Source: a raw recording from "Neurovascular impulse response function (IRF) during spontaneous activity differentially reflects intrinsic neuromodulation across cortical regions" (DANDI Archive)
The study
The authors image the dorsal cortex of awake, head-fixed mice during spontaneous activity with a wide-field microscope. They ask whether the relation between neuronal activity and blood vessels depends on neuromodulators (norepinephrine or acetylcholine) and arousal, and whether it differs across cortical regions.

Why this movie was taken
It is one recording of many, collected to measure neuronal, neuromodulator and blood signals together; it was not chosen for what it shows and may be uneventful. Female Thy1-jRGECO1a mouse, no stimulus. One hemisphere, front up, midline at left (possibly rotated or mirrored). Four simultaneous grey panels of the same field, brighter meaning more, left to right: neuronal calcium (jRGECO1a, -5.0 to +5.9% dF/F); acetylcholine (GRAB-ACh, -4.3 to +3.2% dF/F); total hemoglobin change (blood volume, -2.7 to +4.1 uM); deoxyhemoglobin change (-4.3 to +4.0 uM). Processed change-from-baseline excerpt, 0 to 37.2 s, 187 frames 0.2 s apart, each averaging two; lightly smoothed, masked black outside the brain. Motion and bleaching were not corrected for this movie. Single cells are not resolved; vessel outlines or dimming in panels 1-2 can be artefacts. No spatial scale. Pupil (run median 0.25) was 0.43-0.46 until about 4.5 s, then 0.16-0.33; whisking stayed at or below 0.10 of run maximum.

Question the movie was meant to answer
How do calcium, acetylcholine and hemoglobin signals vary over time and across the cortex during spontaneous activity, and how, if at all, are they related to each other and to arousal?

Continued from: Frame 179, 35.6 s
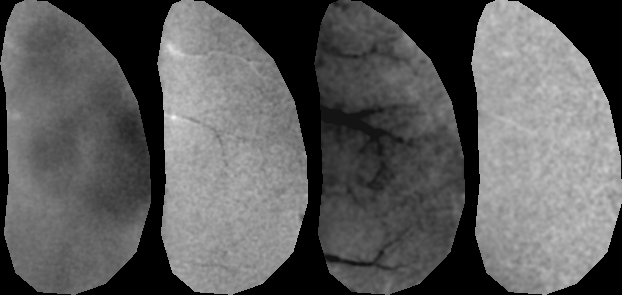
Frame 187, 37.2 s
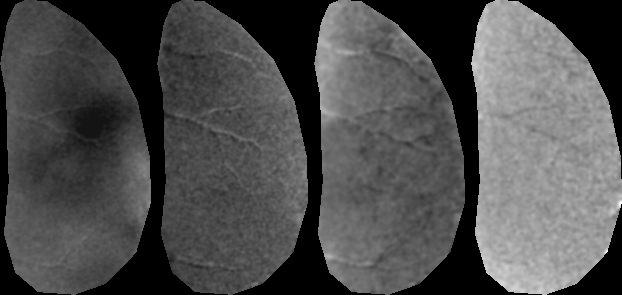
Blood supply now visibly answers the lateral firing that the venous emptying had hidden. The veins largely refill by 35.8 s, too fast for arteriolar control. The putative lateral arteriole then fills to a peak near 36.4 s without matching deoxyhemoglobin, about 1 s after the firing. Deoxyhemoglobin, highest frontomedially at 35.8 s, eases but stays above baseline. By 37.0 s the central vein's lateral tributaries are better oxygenated than the tissue, consistent with arterial inflow reaching them, while the arteriole fades and lateral blood volume wanes.

Acetylcholine stays raised frontomedially at 35.8 s despite refilled vessels and high deoxyhemoglobin, which favours real release. It falls by 36.6 s as deoxyhemoglobin eases and blood volume holds, so release probably wanes. GRAB-ACh later brightens along the tributaries, fitting reduced absorption there.

Meanwhile medial-central and posterior neurons activate, then quieten by 36.4 s as acetylcholine falls. Anterolateral neurons become deeply silent, and lateral-rim firing resumes by 37.2 s, restoring segregated activity.

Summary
Cortical neurons fire, arterioles send in oxygenated blood, and veins carry away what tissue has extracted; cholinergic axons add an arousal-linked signal. At 0 s, with the pupil large, acetylcholine was high and deoxyhemoglobin low, so supply exceeded use, and medial-central neurons burst at 0.6, 1.2 and 2.0 s. Acetylcholine fell before the pupil constricted near 4.5 s, and by 4.8 s deoxyhemoglobin had risen above baseline hemisphere-wide.

Afterwards neurons fired in shifting anterolateral, lateral and posterior patches beside deeply silent cortex (9.0, 20.4, 37.2 s). Local blood volume followed local firing by about 1 s, with a putative arteriole filling without matching deoxyhemoglobin (27.0-30.0, 36.4 s). Each relief was brief; extraction then regained the upper hand, for example at 20.4 and 32.8 s.

Nine abrupt jumps (7.8, 12.8, 16.0, 18.6, 21.8, 24.0, 30.2, 33.0, 35.6 s) raised GRAB-ACh and medial-central calcium, most with sudden venous blood loss. In eight of the nine, whisking in the surrounding 1.5 s was slightly above its run median, so brief twitches or arousals are the likeliest cause.

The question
The movie answers partly. Calcium varied most regionally, whereas acetylcholine and deoxyhemoglobin changed largely hemisphere-wide. After 5 s calcium tracked acetylcholine closely in medial-central cortex (correlation about 0.8, little changed after allowing for hemoglobin) but hardly at all in frontal and lateral cortex. Acetylcholine followed arousal on two scales: it was high with the large pupil, essentially one transition, and with the pupil small it still rose with slight whisking (rank correlation 0.84 across 1.5 s intervals; about 0.7-0.8 in three other recordings of the set). Pupil size did not show these brief events. Blood volume followed regional calcium at about 1-1.4 s in lateral cortex (correlation about 0.6) and more loosely elsewhere, while deoxyhemoglobin was about 1.5 uM lower, hemisphere-wide, 1 s after the jumps. Acetylcholine and deoxyhemoglobin moved oppositely; absorption explains part, as the veins show, but not the 7.8 s jump. Uncorrected motion, bleaching and coarse whisking data prevent causal conclusions.

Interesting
1. A lateral-anterior site fell deeply silent repeatedly in nearly the same place (9.0, 20.4, 34.2, 37.2 s), often beside an active patch. It could be a local network prone to down states or inhibited by its neighbours. The recurrence is fairly certain, the mechanism not. Electrode recordings there, or silencing the neighbouring patch, would test it.

2. The jumps may be twitch-linked micro-arousals: acetylcholine pulses, medial cortex becomes active, local bursts stop, and veins empty while the lateral arteriole stays full (30.2 s). In other work whisker twitches accompany whole-body twitches (PMC13326863), and small movements raise intracranial pressure, which affects venous outflow (PMC8802326). Confidence is moderate for the link to movement, low for the venous mechanism. A recording gap is less likely, because whisking predicts the jumps and calcium falls as steeply without one (26.8 s). Face video at full frame rate, respiration, raw frames and a non-binding sensor would decide.

3. The central vein seemed to carry well-oxygenated and deoxygenated streams side by side around 4.0-4.8 s, each from a different tributary. This could let venous oxygen report regional supply-demand balance. Confidence is moderate to low, as slight motion can mimic it. High-resolution oxygen and flow imaging across the trunk would test it.

